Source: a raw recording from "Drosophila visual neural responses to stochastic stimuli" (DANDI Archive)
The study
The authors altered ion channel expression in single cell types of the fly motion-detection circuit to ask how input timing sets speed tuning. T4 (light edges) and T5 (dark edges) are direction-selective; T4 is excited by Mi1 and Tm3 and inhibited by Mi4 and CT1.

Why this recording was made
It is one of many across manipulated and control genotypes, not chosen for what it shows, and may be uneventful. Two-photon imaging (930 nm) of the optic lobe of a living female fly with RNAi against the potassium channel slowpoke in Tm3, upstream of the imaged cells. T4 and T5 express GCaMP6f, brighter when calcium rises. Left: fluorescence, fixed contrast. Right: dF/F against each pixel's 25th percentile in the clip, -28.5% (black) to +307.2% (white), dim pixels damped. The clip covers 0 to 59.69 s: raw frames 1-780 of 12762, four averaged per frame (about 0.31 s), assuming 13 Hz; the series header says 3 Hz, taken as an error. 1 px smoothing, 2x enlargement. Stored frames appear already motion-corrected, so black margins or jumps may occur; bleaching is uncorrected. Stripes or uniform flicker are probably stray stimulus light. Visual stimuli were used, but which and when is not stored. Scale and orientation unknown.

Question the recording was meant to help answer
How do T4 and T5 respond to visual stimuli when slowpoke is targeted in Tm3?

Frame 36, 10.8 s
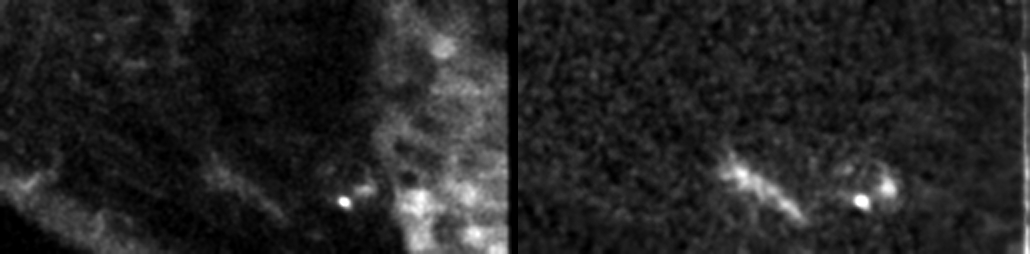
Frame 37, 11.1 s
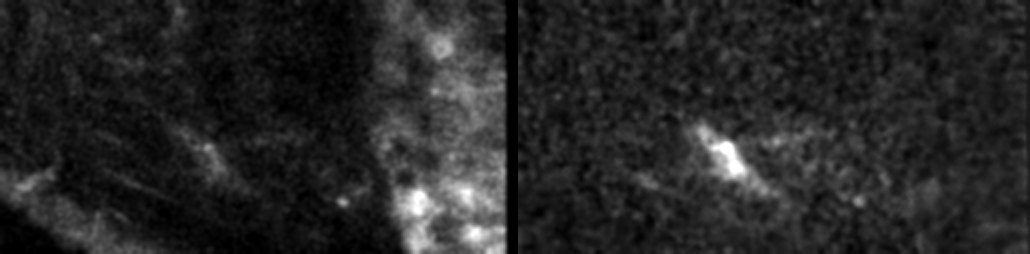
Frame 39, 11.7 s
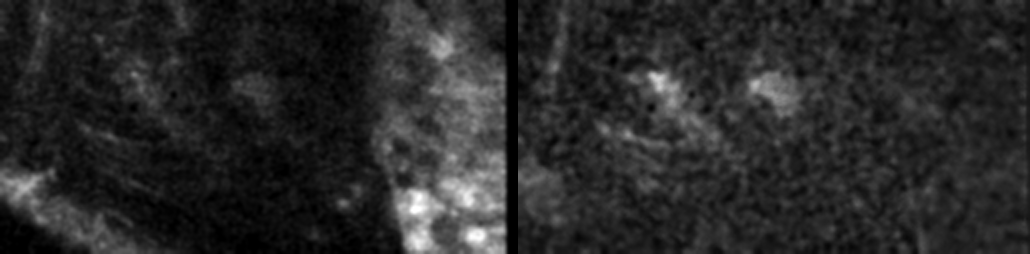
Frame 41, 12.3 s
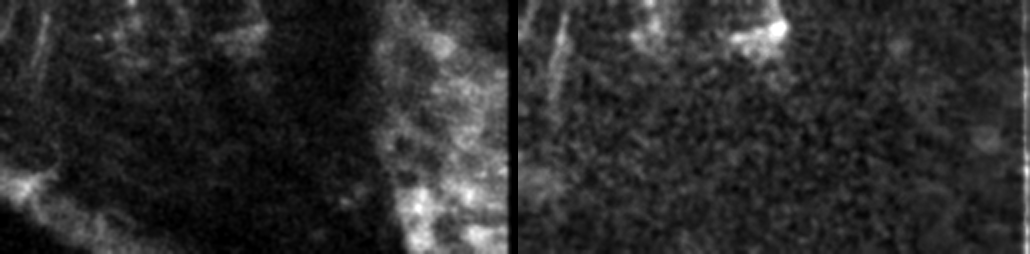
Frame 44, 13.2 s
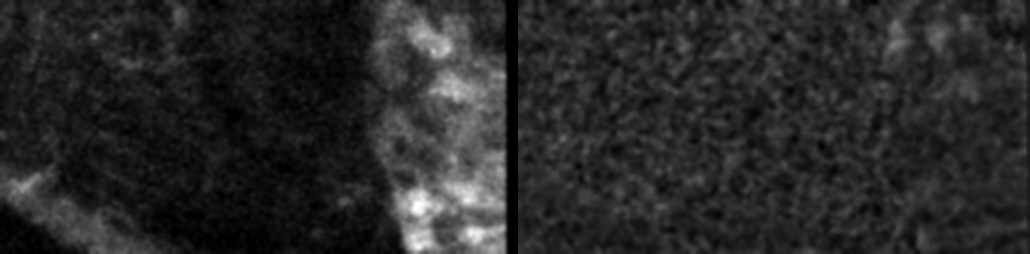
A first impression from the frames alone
The inner far band is locked to the start of each light bout and does not fit the to-and-fro sweep. If one edge crosses a strip of the visual map and returns at the same speed, each site's outbound and return times should add up to the same number. Fibre-zone sites roughly do this: the spot beside the neuropil (about 10.7 + 35.7 s), the patch site (11.7 + 34.8 s) and the outer bar or tangle site (12.3 + about 34.4 s) all give about 46.4 to 46.7 s. The outer band is compatible (about 12.0 + 33.8 to 34.5 s). The inner and middle band is not: about 9.5 + 33 s gives roughly 42.5 s, and the repeat at 57.8 s agrees. It rises early in both directions, at nearly the same phase of a roughly 24 s light cycle. This sharpens the order puzzle in the summary. The inner band may be answering stimulus onset or mean luminance, may view a place off the sweep axis, or may belong to another T4 subtype. Crossing axons would not produce it. The first-bout inner rise is weak (about a fifth) and sampling is 0.3 s.

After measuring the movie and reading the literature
Part of a fly motion band responds early
In one fly, as light seemed to sweep one way and then back, most measurable spots lit up in mirrored order, but one stretch of tissue brightened near the start of all three light periods; why is not known.

Three tests that the cause needs cannot be run here: aligning to a stimulus log, following single cells, and timing at the native rate. What follows is therefore a timing observation in one fly, with its cause open.

T4 and T5 cells map visual space, so an edge that crosses and returns should activate each place at two times with a constant sum. In this clip the sums are narrow: 889 of 946 passing positions lie between 45.4 and 47.1 s. That overstates the evidence, because outbound times span only about 2 s. The sharper test, the slope of return against outbound time, gives -0.42 rather than -1. The mirror rests better on widely separated sites, five of five at 46.1-46.5 s. It was not cleanly shown in any of the five other movies, where slopes were near zero or the picture shifted.

The inner far band departs from this. It rises early in 3 of 3 light bouts, at 9.8, 33.2 and 57.8 s, and none of 22 quiet windows reaches any of them. Its sum is about 43 s. Only 9 of 141 positions pass in both bouts when pixels are tested singly, so the claim belongs to the pooled region. The middle band is not simply early: it also carries a later pair that obeys the mirror. Dark edges show no clear departure, 71.7 s by peak and about 70.4 s by half-rise, against sites at 70.8 to 72.3 s.

Could processing have made it? Four-frame averaging and smoothing blur times and mix neighbouring cells, and pooled pixels can create a false two-way response. They cannot create three rises of this size. Stray light is too small and no shift falls on the 33.2 s peak. The clip holds one return sweep.

Mixed cells predict different pixels for the two directions. Same-direction maps do agree best, 0.80 against 0.68 and 0.64, but the difference is modest and drift contributes. A light-onset response predicts equal phase and the same pixels, which is roughly seen, but not a threefold amplitude difference, and T4 and T5 hardly respond to flashes in controls (PMC13211874). I cannot choose between them.

An Mi1 control shows a weaker early rise at 8.6, 32.3 and 56.6 s, passing 3 of 3 bouts pooled but 6 of 12 sub-strip tests. I first called it absent; that was wrong. It speaks against a genotype effect. The source paper could not be opened.

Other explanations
(B) Light onset or mean luminance, about 40%. For: 3 of 3 bouts start at nearly the same phase of the 24 s cycle, half-rise spacing 23.5 and 23.8 s; no travel resolved along the band; similar pixels in both directions; suggestive early rise in a control fly. Against: amplitude varies threefold; dark timing gives no matching pattern; T4 and T5 hardly respond to full-field flashes in control flies (PMC13211874).
(C) Off-axis receptive field or screen geometry, about 12%: untestable without the log.
(D) Haze, motion or focus, about 6%: haze step about 64 raw units against about 440 at 33.2 s; no shift at that peak, though shifts occur at 30-32, 34 and 35.5 s. The weak 9.8 s rise is the most exposed.
(E) Tm3 slowpoke RNAi, about 2%: one fly, and the control points the other way.

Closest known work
Nearest opened: PMC13211874 (passages). T4 and T5 hardly respond to full-field flashes in controls; blocking C2 or C3 makes T4 of all layers respond strongly to light onset. Same: T4 can show a light-onset response. Differs: axon terminals, flashes, other cells manipulated. Left as new: only an early, non-mirrored band component during apparent edge sweeps, in one fly.
PMC5047565 (opened, one passage returned): directional regional responses of T4/T5 terminals, retinotopy suggested; no to-and-fro timing test.
PMC6797552 (opened, passages): antero-posterior inversion in the second chiasm; could reverse order between neuropils, not change a time sum.
PMC7069908 (opened, passages): review, background.
PMC5582866, PMC4978522 (not opened): T4/T5 direction selectivity, from search results only.

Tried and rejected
Withdrawn from my first version: mirrored timing in 5 of 5 movies (narrow sums came partly from narrow timing ranges; slopes +0.03, -0.08, -0.75, +0.15, -0.35 in rec_15982263, rec_15982882, rec_15983302, rec_15982751, rec_15983234; the -0.75 movie has a 5 px shift at 33 s, the last has jumps); absence of the early component in the control; 'slightly late' dark timing and the luminance-change argument built on it; the 36.9 s mirror bump. Rejected as main cause: haze, focus, motion. Also against: the quiet2 map correlates at -0.24 to -0.34 with the early maps after F0 and position are removed, so drift contributes to map similarity.

